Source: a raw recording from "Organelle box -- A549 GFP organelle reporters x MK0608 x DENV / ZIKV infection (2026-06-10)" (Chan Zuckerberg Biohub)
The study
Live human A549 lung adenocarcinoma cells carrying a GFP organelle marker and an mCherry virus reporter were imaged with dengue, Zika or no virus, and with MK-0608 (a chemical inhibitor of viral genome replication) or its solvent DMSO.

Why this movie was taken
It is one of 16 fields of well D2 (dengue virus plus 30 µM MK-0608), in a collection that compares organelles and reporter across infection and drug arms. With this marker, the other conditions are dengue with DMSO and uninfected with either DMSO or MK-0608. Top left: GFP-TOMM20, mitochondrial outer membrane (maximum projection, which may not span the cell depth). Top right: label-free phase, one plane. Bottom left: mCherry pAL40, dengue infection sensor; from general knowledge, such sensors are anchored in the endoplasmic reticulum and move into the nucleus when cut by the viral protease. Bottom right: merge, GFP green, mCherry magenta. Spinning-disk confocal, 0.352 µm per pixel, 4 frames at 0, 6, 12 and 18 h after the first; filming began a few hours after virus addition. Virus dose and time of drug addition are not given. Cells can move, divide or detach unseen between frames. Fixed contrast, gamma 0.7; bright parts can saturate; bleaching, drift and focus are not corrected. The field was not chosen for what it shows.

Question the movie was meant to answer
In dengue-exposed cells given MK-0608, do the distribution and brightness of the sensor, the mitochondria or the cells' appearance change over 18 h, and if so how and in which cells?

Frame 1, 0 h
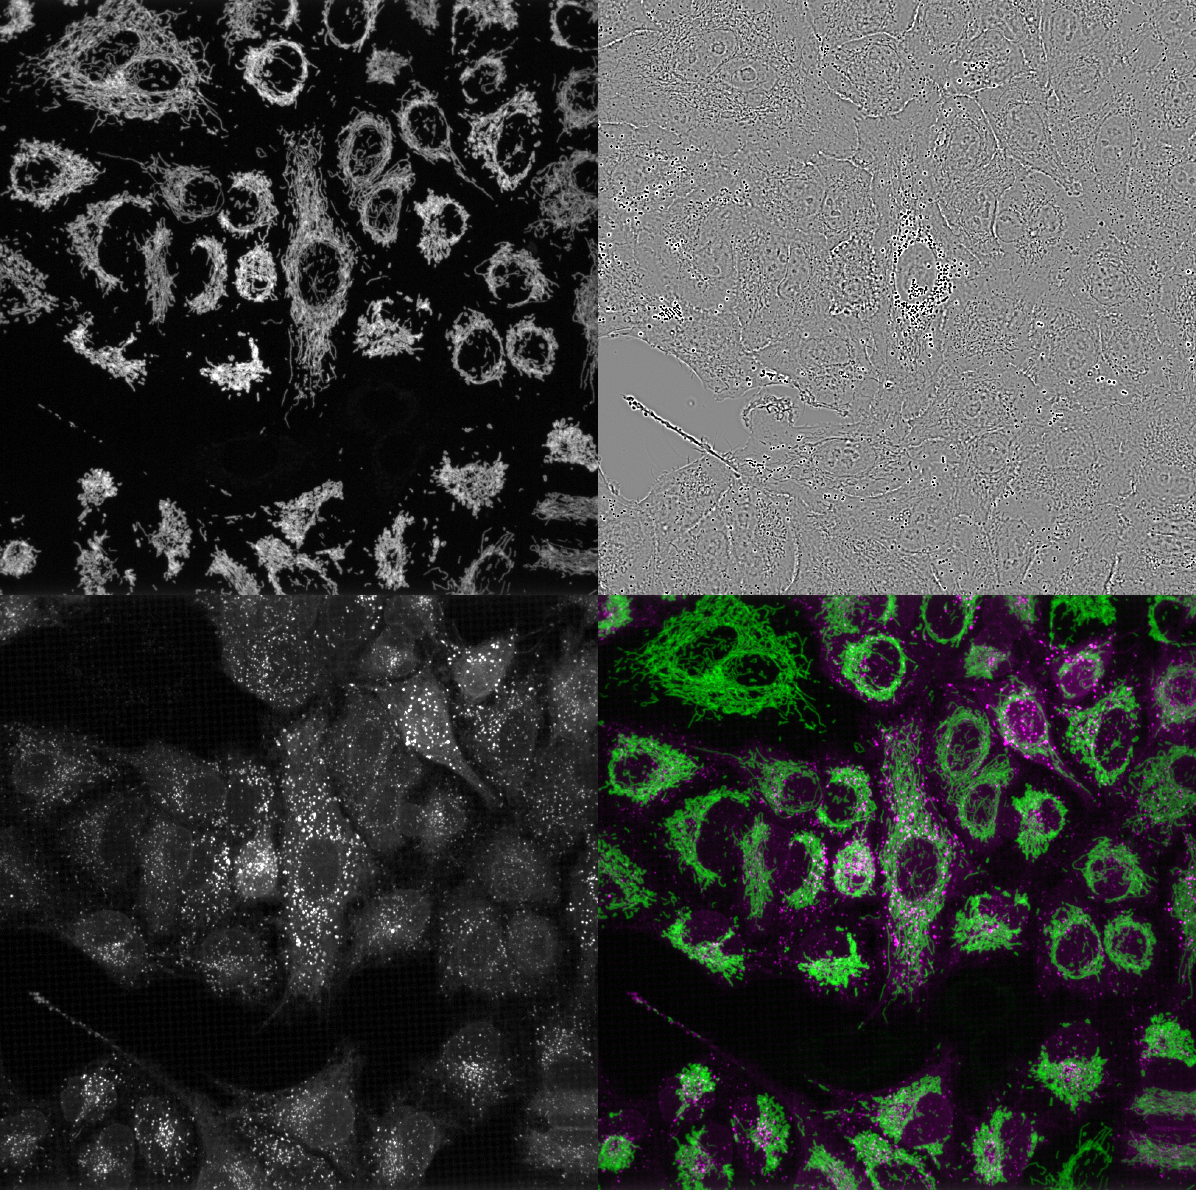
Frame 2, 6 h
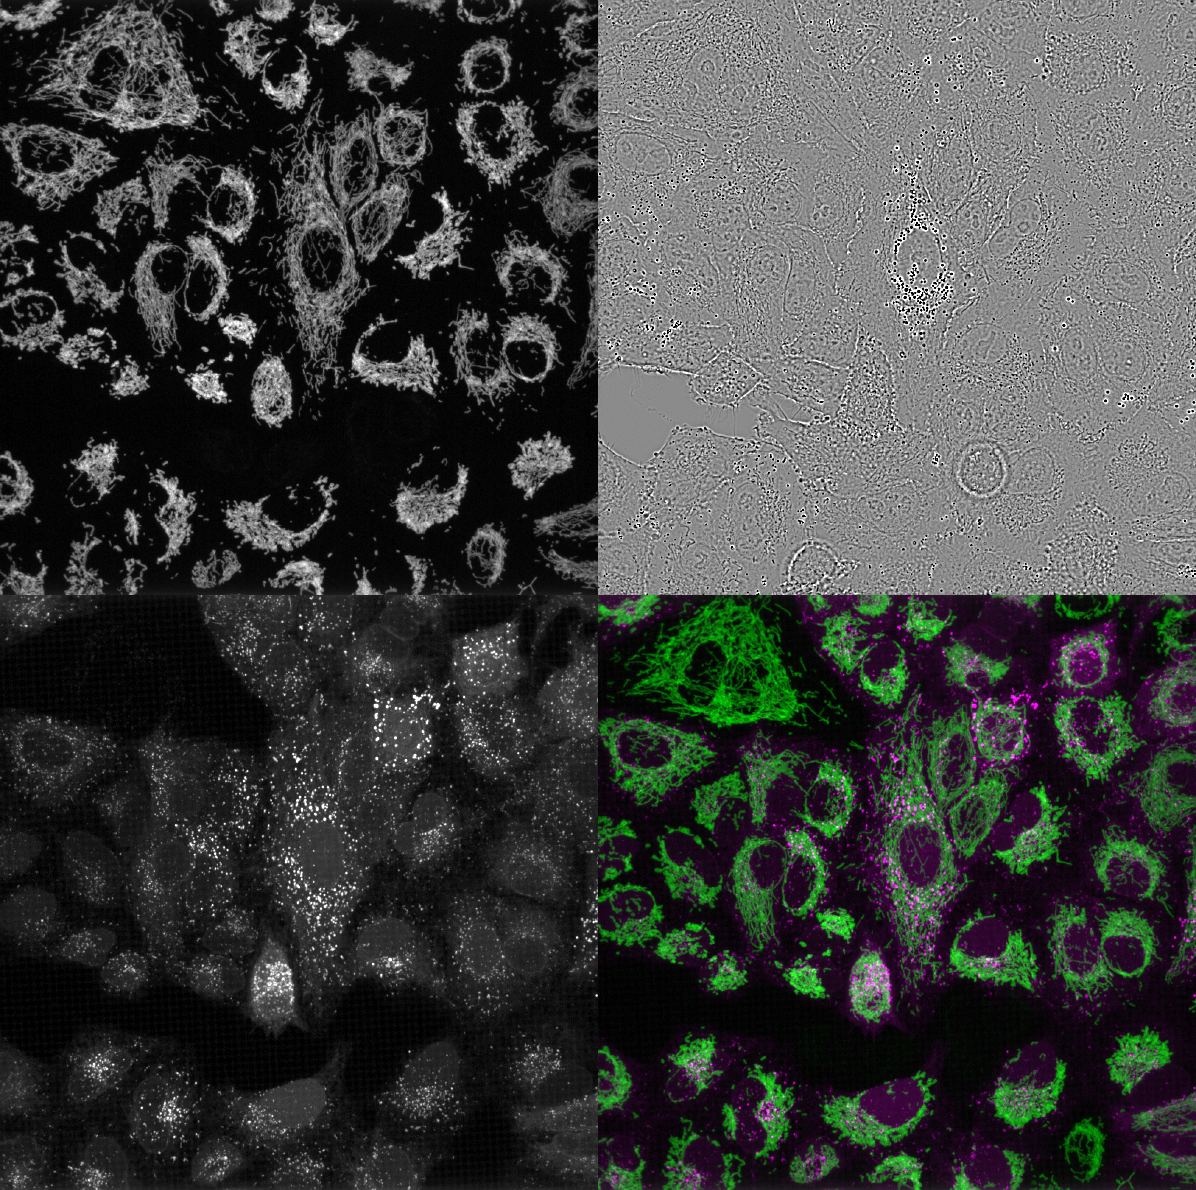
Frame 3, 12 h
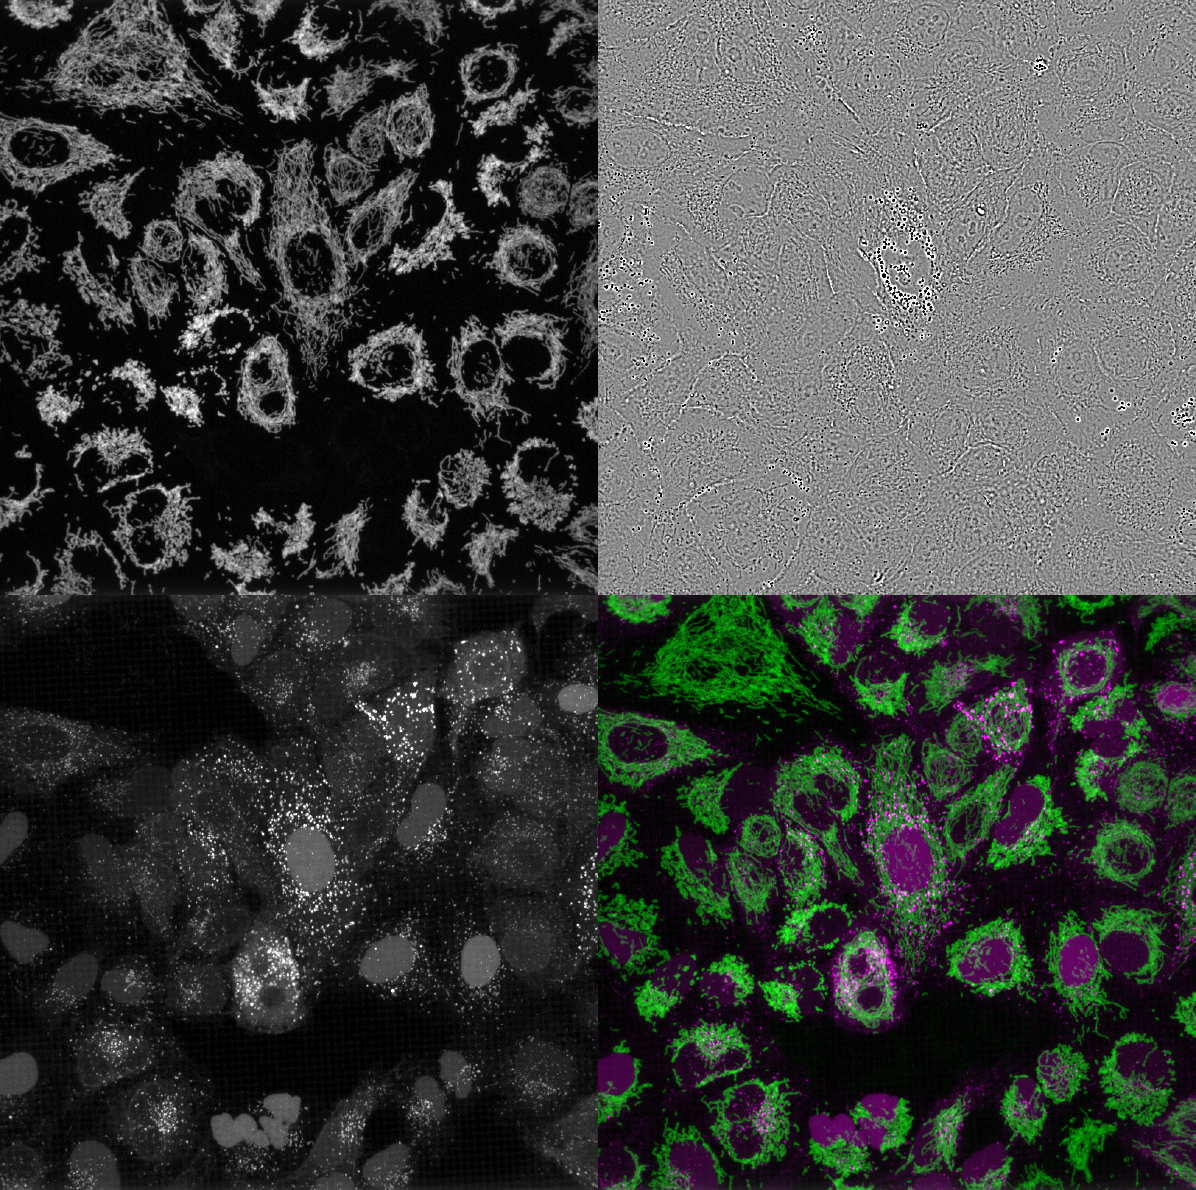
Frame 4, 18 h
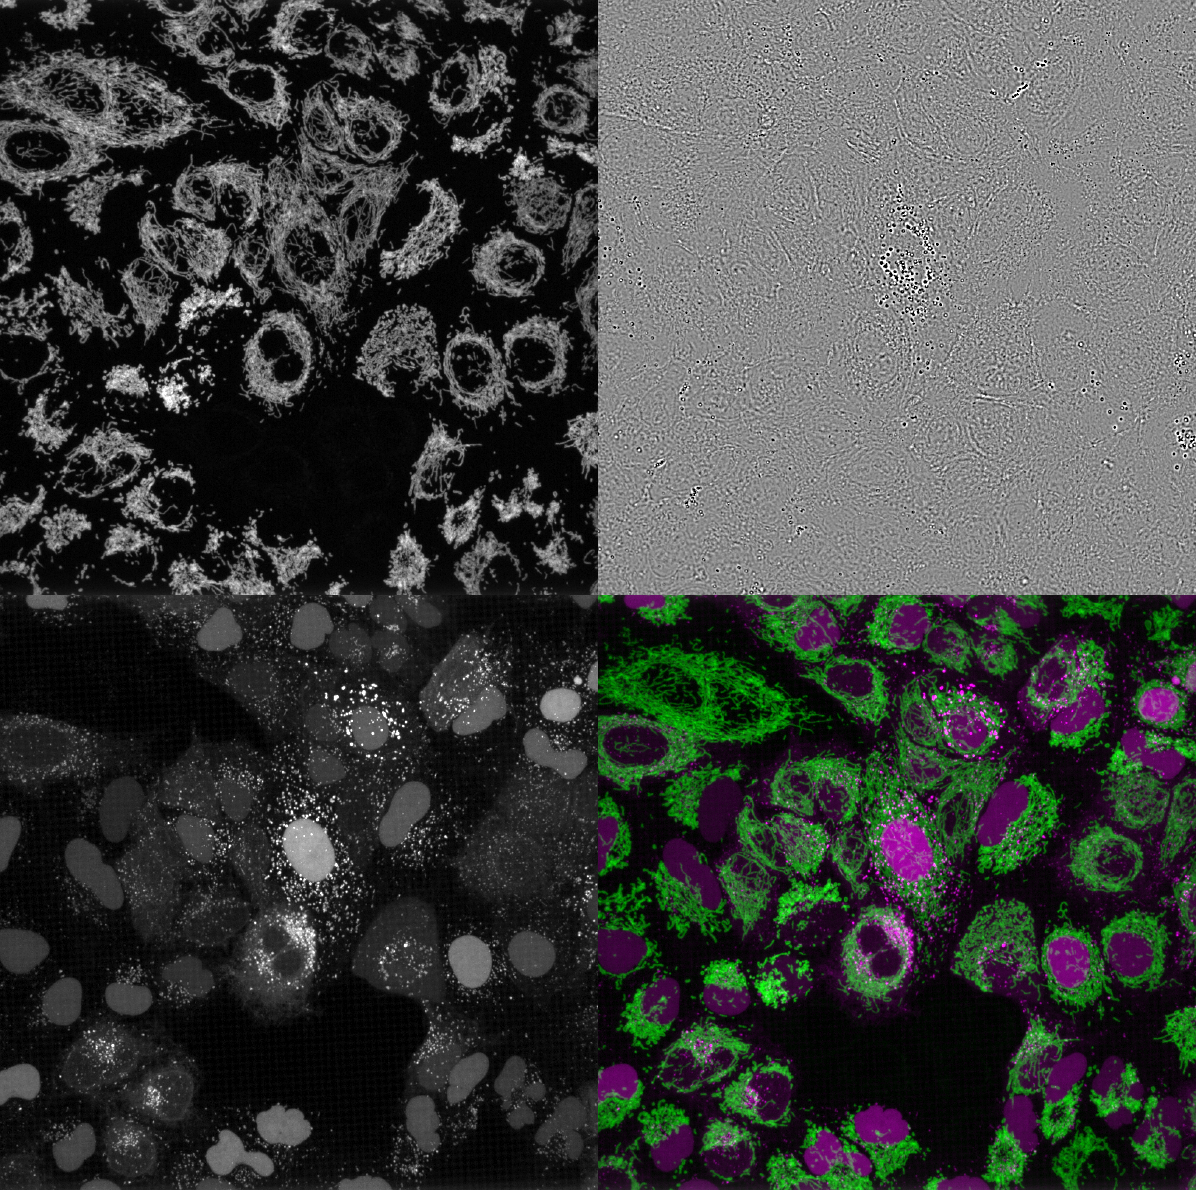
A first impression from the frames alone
Nuclear reporter builds up late under MK-0608 instead of being abolished. Frames show few and weak positive nuclei at 6 h, then about 18 sharp ones at 12 h and about 31 at 18 h (counts from the notes). Uninfected fields show no build-up, and a dengue DMSO field reached this stage earlier. MK-0608 is known to block viral RNA synthesis. The inference is that residual replication, or protease made from incoming RNA, crosses the sensor's threshold several hours later. Because freed mCherry can accumulate in nuclei, a rising signal at 12 to 18 h does not by itself prove that viral RNA is still increasing.

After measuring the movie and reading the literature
Dengue sensor lights up about six hours later
In three of three views of one drug-treated dengue well, the infection sensor still moved into many cell nuclei, but about six to eight hours later than in two views of one untreated infected well, and it stayed out of nuclei in one uninfected drug-treated view; with one well per condition, the drug is a likely but unproven cause.

The test that matters most cannot be run: with one well per arm and no viral RNA measurement, the delay cannot be pinned on the drug. What can be checked is the delay itself.

Dengue makes a protease that cuts its own polyprotein. Sensors of this kind sit at the endoplasmic reticulum until it cuts them, and the freed mCherry then gathers in the nucleus (general knowledge; similar sensor). MK-0608 blocks the viral polymerase, so one might expect empty nuclei. The first reader saw nuclei fill late instead.

The pixels confirm it. Strongly positive nuclei at 0, 6, 12 and 18 h number 0, 0, 10 and 31 in the main field, and 0/0/23/39 and 0/0/25/41 in two more fields of the well. Two dengue-plus-DMSO fields already have 15 and 24 at 6 h, and 47 and 52 at 12 h. One uninfected field with MK-0608 has none. The treated fields lag by roughly 6 to 8 h, limited by 6-h frames. A second test chose nuclei from mitochondria alone: at 6 h 1 of 23 treated nuclei is positive against 7 of 16 with DMSO, and 0 of 36 uninfected nuclei over all times.

The lag is not a pure shift. Treated nuclei at 12 h are as bright as DMSO nuclei at 6 h, and matched nuclei then gain similar amounts (ratio 0.86, range 0.68-1.14). But treated nuclei at 18 h are dimmer than DMSO nuclei at 12 h (p=0.013) and fewer.

The best explanation is incomplete inhibition: replication is slowed and protease reaches the cutting level later. The reader's residual replication is plausible. Protease from incoming genomes alone fits less well, because treated nuclei look uninfected at 6 h and then rise quickly, but a detection threshold could hide an early rise. A lower effective virus dose in D2 would give the same curves. Published work on this compound reports EC50s of 5-15 µM for related viruses and a partial fall in Zika RNA at 22 µM, so breakthrough at 30 µM is unsurprising, although antigen was nearly abolished at 11 µM in Vero cells.

Projection or display could change brightness, but would not fill nuclei sharply in 5 of 5 infected fields and 0 of 1 uninfected. Only 3 of 16 treated and 2 of 16 DMSO fields were seen.

No paper accompanies the record. Sensor timing without drug and inhibition by this compound are published separately. I found no report joining them, but the result is what a partly effective antiviral should give.

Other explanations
1. Less virus, different cell state or another well effect in D2. For: one well per arm, dose not given; a lower dose would also delay onset. Against: nothing decisive; the three MK fields share a well. About 22%.
2. Protease from incoming genomes only, replication fully blocked. For: a polymerase inhibitor does not stop translation of incoming RNA (established knowledge), and freed sensor accumulates. Against (inference): steady low protease should give an early, slow rise, but at 6 h MK nuclei have uninfected-like ratios (0.84 against 0.89, n=23 and 6, p=0.65), then 10-25 strong nuclei per field at 12 h. A detection threshold could hide an early rise, so not excluded. About 8%.
3. Drug added late or activated slowly, so some cells had begun replicating. For: addition time unknown; with Zika, potency falls when added after ~10 h. Against: might spare early cells rather than shift all fields. About 7%; can combine with the main explanation.
4. Leak, division, cell death or bleaching. Against: 0 strong nuclei in the uninfected MK field at all four times. Below 3%.
5. Lower sensor expression with drug. Against: uninfected MK red panel mean steady at 0.066-0.069; no uninfected DMSO comparison. Below 3%.
6. Imaging or excerpting. If the red panel is also a projection (not stated), cell thickness could alter brightness, but not make sharp, filled nuclei only in infected fields. Fixed contrast is shared; gamma was undone. Field choice remains possible: 3 of 16 MK and 2 of 16 DMSO fields seen. Below 3% as sole cause.

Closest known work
Nearest: PMC4862633 (passages opened): 7DMA, the same compound, on Zika in Vero cells. Dose-dependent partial suppression; cites EC50s of 5-15 µM for other flaviviruses; potency lost if added after ~10 h; delayed disease in mice. Same: drug, partial or delaying effect. Differs: Zika, endpoint assays, no live sensor; antigen nearly gone at 11 µM.
PMC9640912 (passages opened): FlavER, ER-anchored sensor with nuclear signal; in dengue-infected cells translocation from ~8 h, half maximum ~14 h, none in mock; cut fragment follows NS3. Differs: no polymerase-inhibitor arm in the passages read.
PMC5850402 (passages opened): Zika sensor in A549; nuclear entry from 9.5 h, none in mock; suggests antiviral screening. I saw no drug time course.
PMC10541152 (passages opened): NITD008 inhibits reporter dengue and Zika dose-dependently. Differs: another nucleoside, endpoint readout.
PMC5697845 (abstract only): dengue protease sensor with Cre readout.
Left as new: only the live single-cell timing of this drug's effect on a dengue sensor in A549 cells, in one well.

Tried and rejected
First threshold segmentation mixed cell bodies with nuclei; replaced by an edge-contrast, smoothness and solidity test. A loose contrast of 1.7 was rejected because it gives up to 7 objects in the uninfected field. Nuclei picked from mitochondria alone agree in direction but find only 3-15 per frame, including some non-nuclear gaps. A pure 6-h time shift was tested and not fully supported: MK 18 h is dimmer and sparser than DMSO 12 h. Bleaching, saturation, scaling, division and leak rejected as main causes. Two decoded folders on disk were not among the movies I opened; the viewer refused them, and they were not used. Phase is too weak to judge cell health.

